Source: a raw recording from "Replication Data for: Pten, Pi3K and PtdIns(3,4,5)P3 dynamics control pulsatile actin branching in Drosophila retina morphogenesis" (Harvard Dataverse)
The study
The authors film living Drosophila retinas (pupal, inferred; exact age not recorded) by confocal microscopy, mostly for about an hour. They compare wild-type eyes with eyes altered for Pten, Pi3K or Rac, using reporters of junctions, F-actin, myosin II, PIP3 and related proteins. Pi3K makes the lipid PIP3 and Pten removes it.

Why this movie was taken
It is one of several junction recordings of eyes mutant for Pi3K21B, the Pi3K regulatory subunit (deletion, EGUF method), for comparison with wild-type and pten3 eyes. Grey is alpha-Catenin::Venus, marking adherens junctions. Single panel, face-on view; each ommatidium normally has four cone cells inside two primary pigment cells, surrounded by lattice cells and bristles. 61 frames about 60 s apart, 0 to 60.0 min; 0.106 µm per pixel is recorded, but the frames are downscaled. No stimulus is recorded. Stacks were z-aligned, Gaussian-smoothed and projected; drift correction is not mentioned. The eye is curved and the imaged slab thin, so dark areas, fading or changes in visible area may reflect focus drift or bleaching, and sudden whole-field jumps probably stage, focus or animal movement.

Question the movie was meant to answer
In an eye lacking this Pi3K subunit, how do cell contacts and cell outlines behave over an hour, if they change at all, compared with other genotypes?

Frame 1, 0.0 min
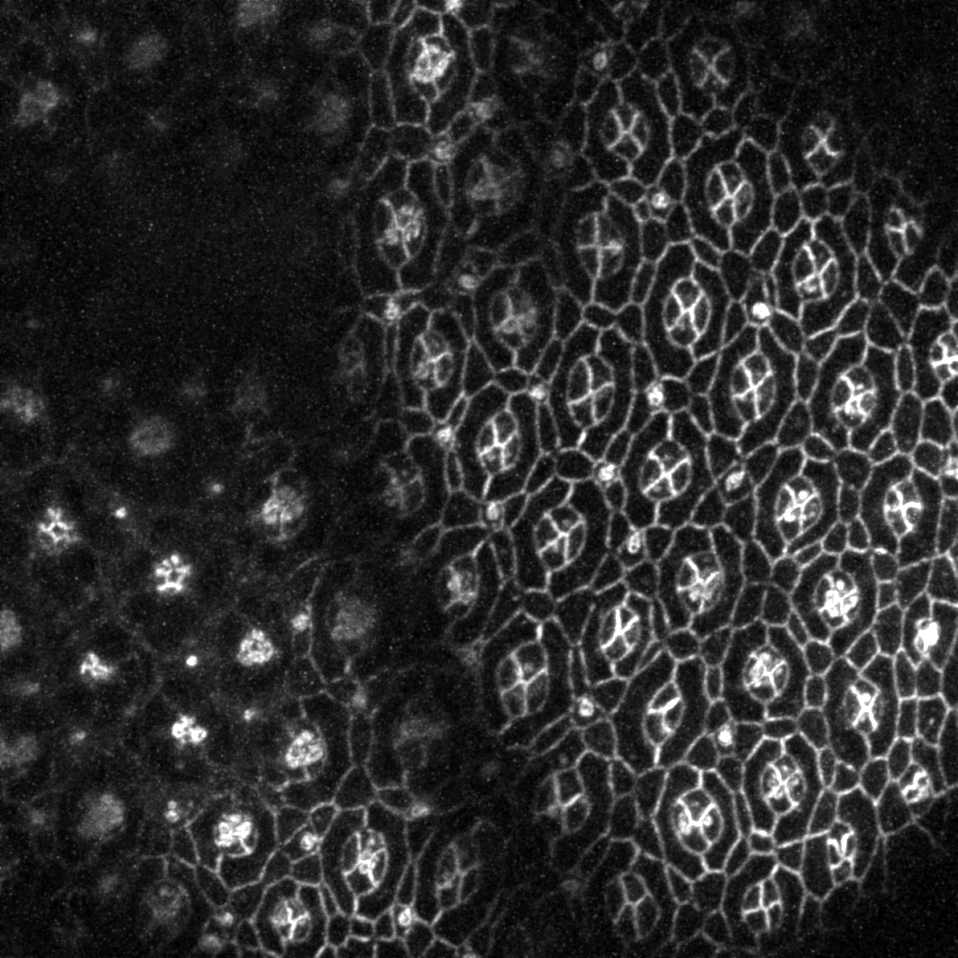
The retina is a sheet of ommatidia held together by adherens junctions, which α-Catenin::Venus outlines here by marking where cadherin complexes connect to actin. In most ommatidia in the focused region, four cone cells meet in a cross or short central contact. Two primary pigment cells wrap around them and join each other at opposite poles of the quartet. Lattice cells fill the space between ommatidia, and small, intensely labelled profiles among them mark bristle groups.

In other work on this tissue, lattice contacts repeatedly shorten and lengthen as myosin II contraction competes with branched-actin protrusion, while intercalation and cell death refine the lattice into a single file. PIP3 made by Pi3K could tune that balance, for instance through Rac. Removing the Pi3K21B subunit tests whether contacts still fluctuate and recover without normal Pi3K regulation.

At the start, primary cells already enclose the quartets and the junctional network is continuous, so this mutation has not prevented basic ommatidial assembly. Lattice cells vary in size and lie side by side in places, suggesting that refinement is incomplete, though one frame cannot separate youth from a mutant defect. Compact rosettes toward the faint side are probably photoreceptor junctions, cut by the imaging slab below the cone-cell level where the eye curves.

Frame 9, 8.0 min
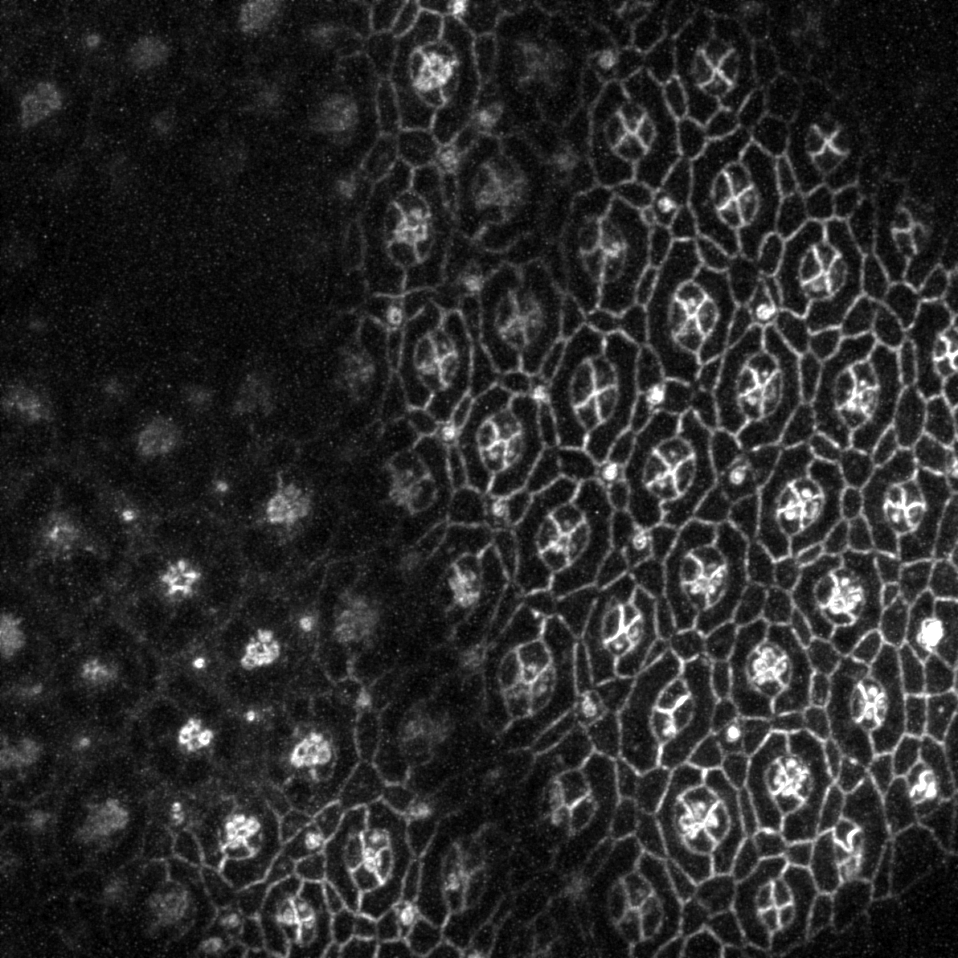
The eye holds its overall architecture over these eight minutes: cone quartets stay enclosed and primary cells stay joined at their poles. A few lattice cells change more. One small cell beside a bristle group, probably a lattice cell, shrinks steadily at the junctional level to a little over half its starting area, while its neighbours close in around it. Elsewhere a short contact between two lattice cells draws down to a point where four cells meet, and the cell next to it widens by about half. α-Catenin outlines stay continuous throughout, so adhesion holds while these cells remodel; contraction of the shrinking borders is the likely cause, though no myosin is imaged here.

Inside some ommatidia, lobed photoreceptor-like junction clusters increasingly overlie or replace the simple cone-cell cross, most plainly toward the lower edge of the network. Meanwhile one rosette in the faint region fades. Surrounding primary outlines persist, so the cone cells have probably not rearranged; small shifts in tissue depth more likely bring different junctions into the projection.

One quartet position keeps a Y-shaped junction throughout, suggesting three cone cells there, though an out-of-plane contact could hide a fourth.

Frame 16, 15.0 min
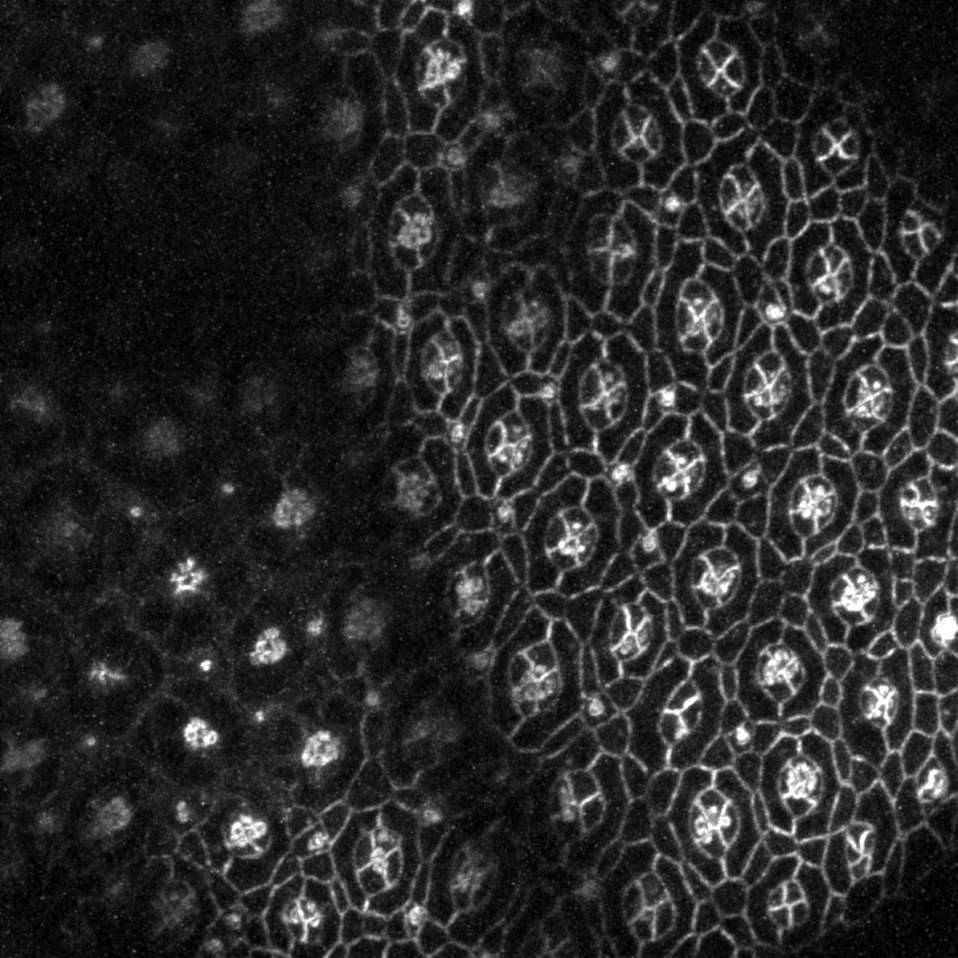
The lattice loses a cell from its surface. The small cell beside the bristle group keeps shrinking and its outline closes at about 14-15 min, leaving a short bright junction where its neighbours now meet directly. The steady narrowing and the sealed seam point to removal from the epithelium and not to a change of focus. In other work, surplus lattice cells are eliminated by apoptosis (PMC1950886), so death is the likely reason, but nothing here reports it, and a bristle-group cell sinking below the surface would look similar. At another site four lattice and primary cells stay poised at one vertex. Elsewhere neighbours are kept, and no gap opens, so adhesion is maintained as the cell leaves.

Inside the ommatidia, lobed clusters, probably photoreceptor junctions, now obscure several central crosses, while lower in the field one quartet's cone-cell outlines become clearer and its cluster less dominant. Lattice outlines also sharpen around ommatidia at the upper margin. These opposite changes across a curved eye fit a small depth or tilt shift better than coordinated cone-cell remodelling.

The Y-shaped quartet shows its three arms cleanly as a spot beside the lower arm dims, and no fourth contact appears.

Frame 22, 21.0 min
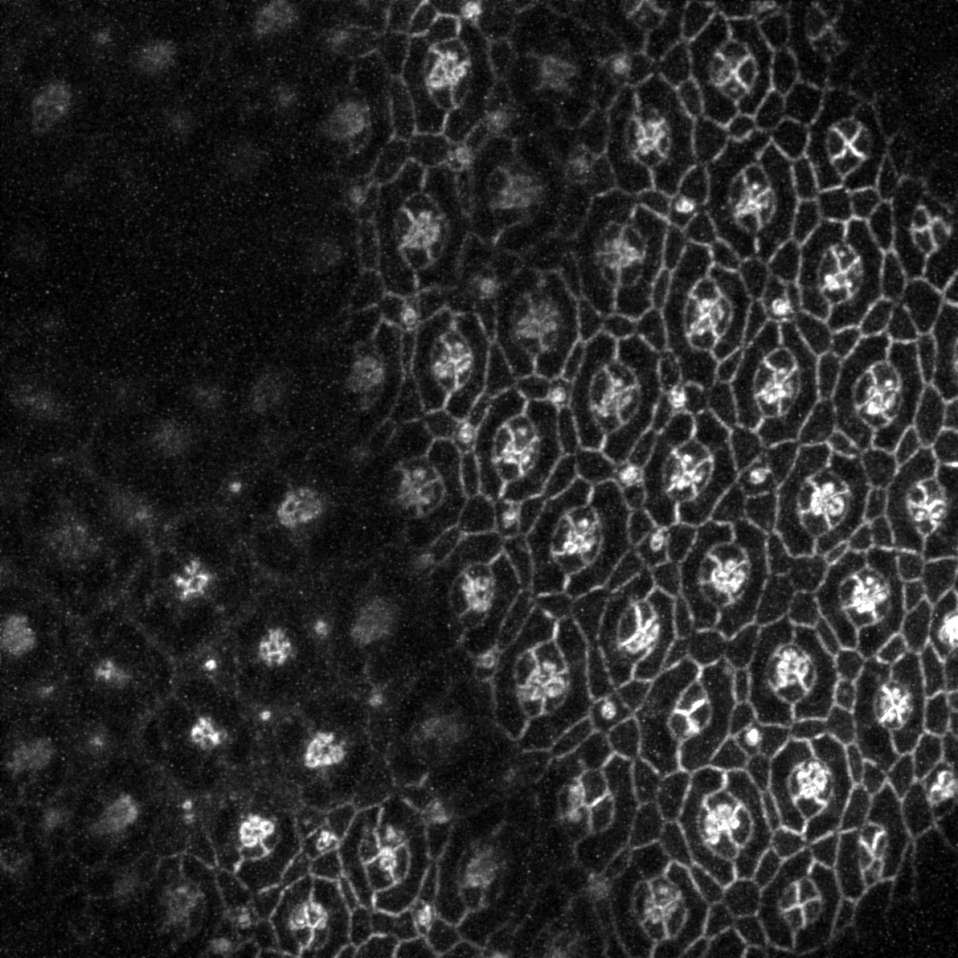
Two lattice cells swap contacts. The vertex where four cells had met opens between about 18 and 22 min, and a lattice cell gains a new border with the primary cell of the neighbouring ommatidium, separating two lattice cells that touched at the start. In other work lattice cells sort by maximising contact with primary cells (PMC1950886), and this exchange goes that way. The cell beside the bristle group does not reappear. A second lattice cell, narrow and lying between two ommatidia, has meanwhile lost about 40% of its starting area. So the lattice is still being refined in this mutant, with adhesion unbroken; a single eye cannot say whether the pace is normal.

Inside the ommatidia, lobed clusters, probably photoreceptor junctions, progressively obscure more cone-cell contacts, including crosses near the upper edge that were clear at 15 minutes. Some quartets along the outer margin still show clean crosses. That graded pattern, with primary outlines unchanged, suggests the imaged slab is cutting slightly deeper through a curved eye, though slight photoreceptor movement toward the surface cannot be excluded.

The Y-shaped quartet keeps its three arms, and the spot by the lower arm returns, probably a junction lying beneath the cone cells.

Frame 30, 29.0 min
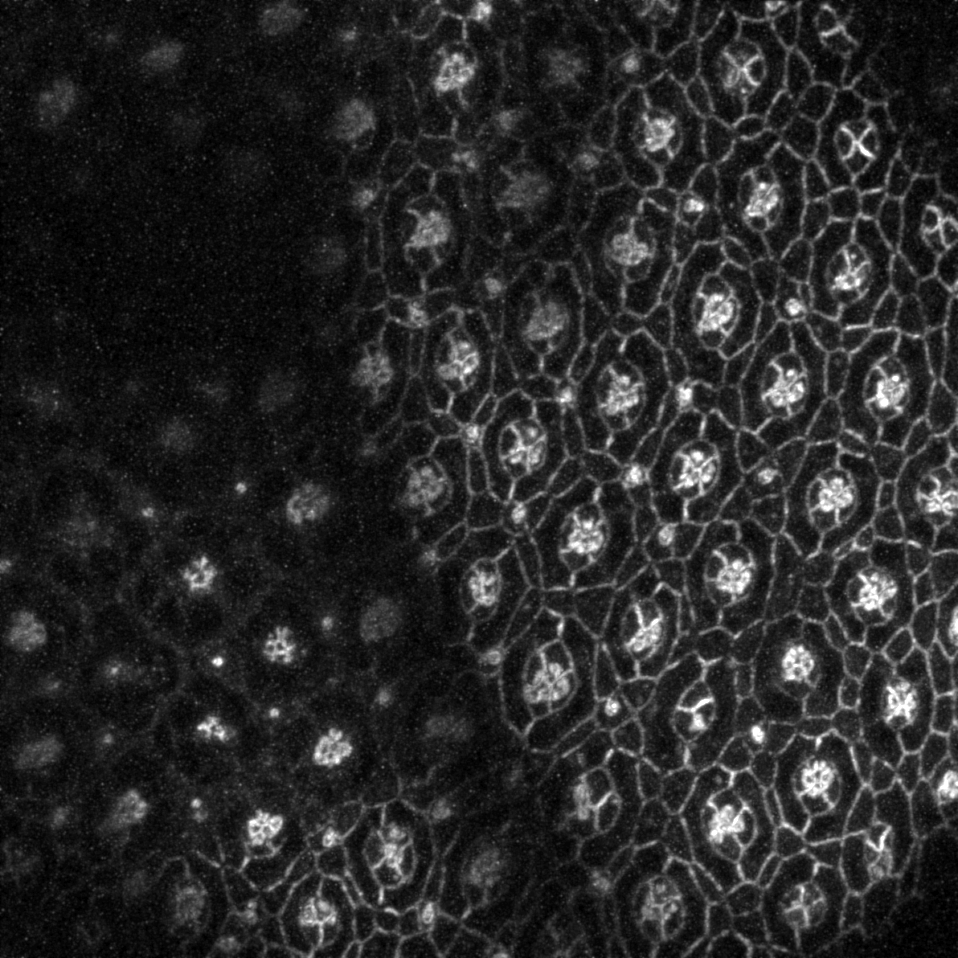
A narrow lattice cell between two ommatidia continues to shrink at the surface. Its two long borders close toward each other until it is a sliver, at 29 min a little under half its starting area and still bounded all round. Because the decline has been gradual since early in the recording and the surrounding outlines stay sharp, the cell is probably being constricted out and not merely tilted. The earlier neighbour exchange holds: the new border between lattice and primary cell lengthens and does not revert. Primary cells still enclose their quartets, so adhesion remains intact without this Pi3K subunit.

In several central and lower ommatidia, the probable photoreceptor junctions resolve into compact rosettes while the cone-cell arms around them fade; one ommatidium at lower right ends as a nearly isolated rosette inside its primary outline. Around the upper-left ommatidium the lattice outlines weaken while its rosette stays visible, strengthening the reading that the slab is sampling deeper tissue rather than cone cells remodelling. The outer margin keeps clean crosses, and the Y-shaped quartet keeps its three arms.

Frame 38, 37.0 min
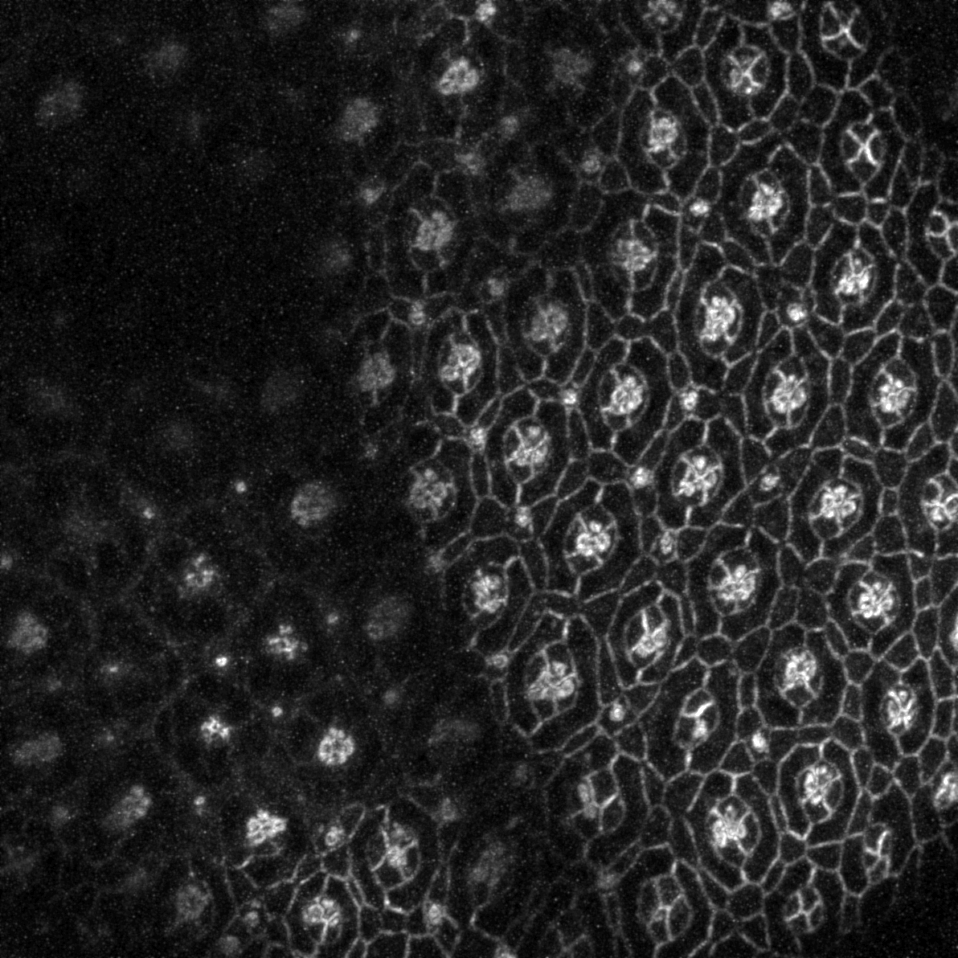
The narrow lattice cell between two ommatidia leaves the surface. Its long borders meet at about 35-36 min, its outline disappears, and the lattice cells at its two ends come together across the gap it left, so the epithelium seals without a hole. A larger cell in the same row expands over these minutes to nearly twice its starting area, which would help take up the space. This is the second such loss in the recording. Apoptotic removal of a surplus lattice cell is the likely explanation, but no death marker is present.

Cone-cell junctions reappear in some ommatidia. The nearly isolated rosette at lower right regains surrounding arms and contacts linking it to its primary cells, and several quartets along the lower and upper margins show clearer partitions. Meanwhile, lattice outlines fade further around upper-left ommatidia whose rosettes persist. Deepening is therefore not one-way across the field: the cone cells probably stayed in place while the slab's depth or tilt shifted across the curved eye. The Y-shaped quartet is unchanged.

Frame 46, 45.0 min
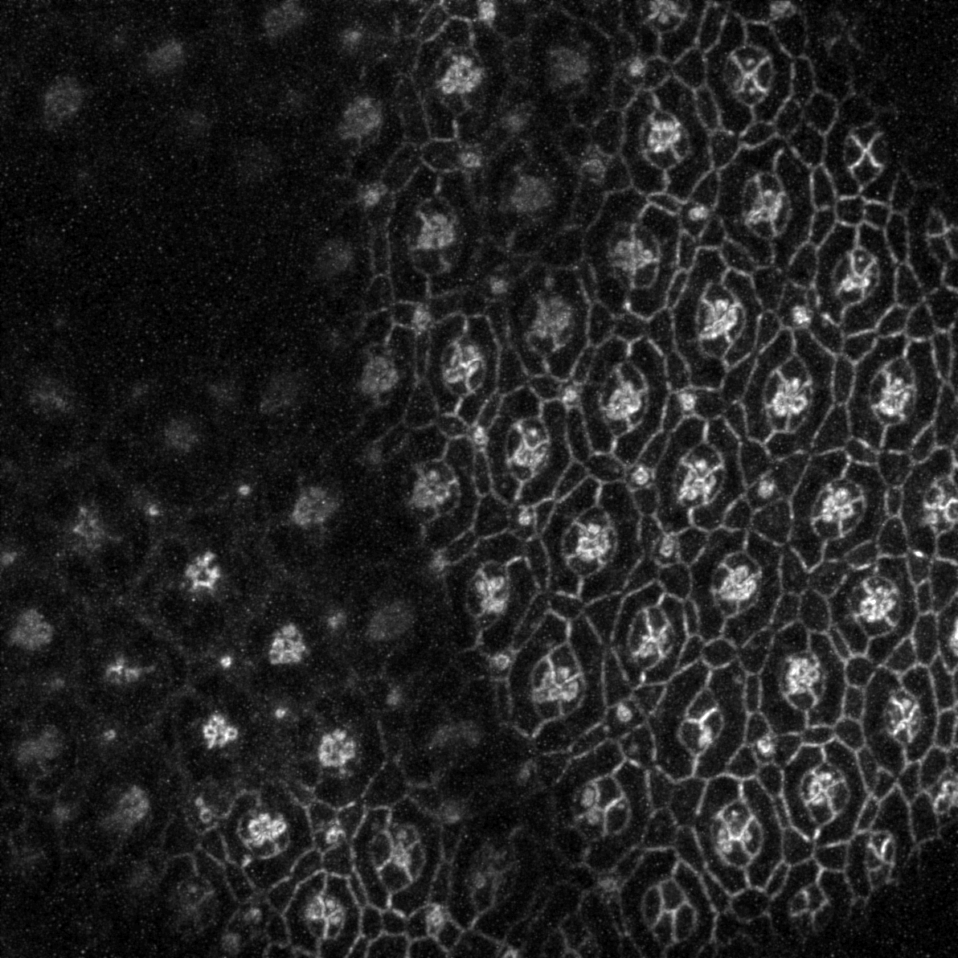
The lattice settles around the gap left by the narrow cell. The cells that flanked it stay in contact, the neighbour that expanded stays enlarged, and no new outline opens between them, even when shallower junctions come into view; the cell has therefore gone from the surface and was not just hidden by depth. I see no further loss or exchange in this interval. Other slender lattice cells between ommatidia keep their width, so a narrow profile alone does not mean a cell is leaving.

Most visible change comes from where the slab cuts the dome of the eye. Around 40 to 41 minutes, the outermost ommatidia at upper right begin to lose their primary and lattice outlines, while rosettes in the faint region brighten and lattice junctions re-emerge around lower and upper-left ommatidia. Several lower-right quartets also regain clean cone-cell contacts. Together these fit a slab now lying more apically: the falling margin drops out as the higher centre shows shallower junctions. Margin loss is therefore probably not junction disassembly.

The Y-shaped quartet shows no fourth contact even in this shallower view, modestly favouring three cone cells.

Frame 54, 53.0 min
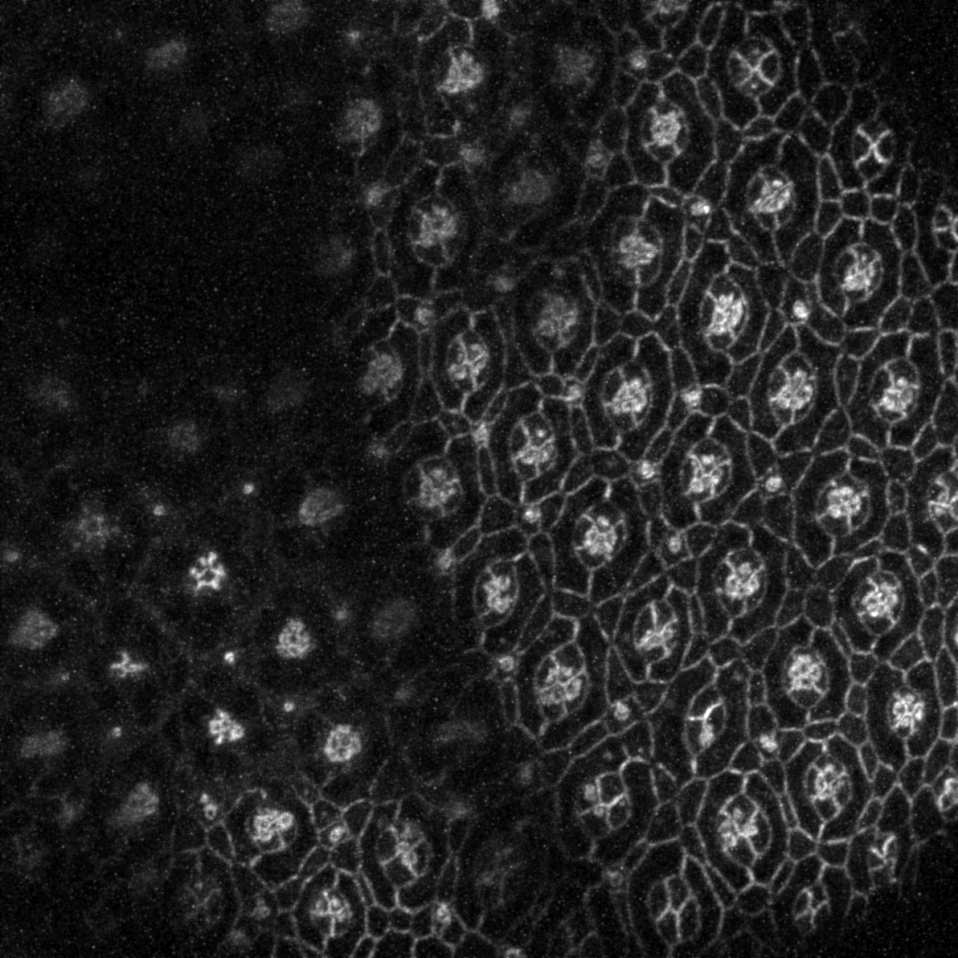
The lattice mostly keeps its neighbours, with one probable further exchange beginning near the upper margin. There, the contact joining two primary cells had ended at a crowded vertex with the lattice cells beyond; from about 48-50 min that vertex opens, and one lattice cell starts to border a primary cell it had met only at a point. The new contact is short and faint, so it could still close again. The seams left by the two lost lattice cells stay shut, and slender lattice cells elsewhere persist.

The shallower view partly reverses in places. A lower-right quartet that showed a clean cross is covered from about 52 min by lobed clusters, probably photoreceptor junctions. Rosettes in the faint region and outlines around the upper-left ommatidia change little, and the upper-right margin stays dim, so any renewed deepening is small or local, perhaps a slight tilt. The primary outline around that quartet is unchanged, so its cone cells probably have not rearranged.

In the Y-shaped quartet the lower arm is blurred by the diffuse spot beside it, so this view adds nothing to the three-cell reading.

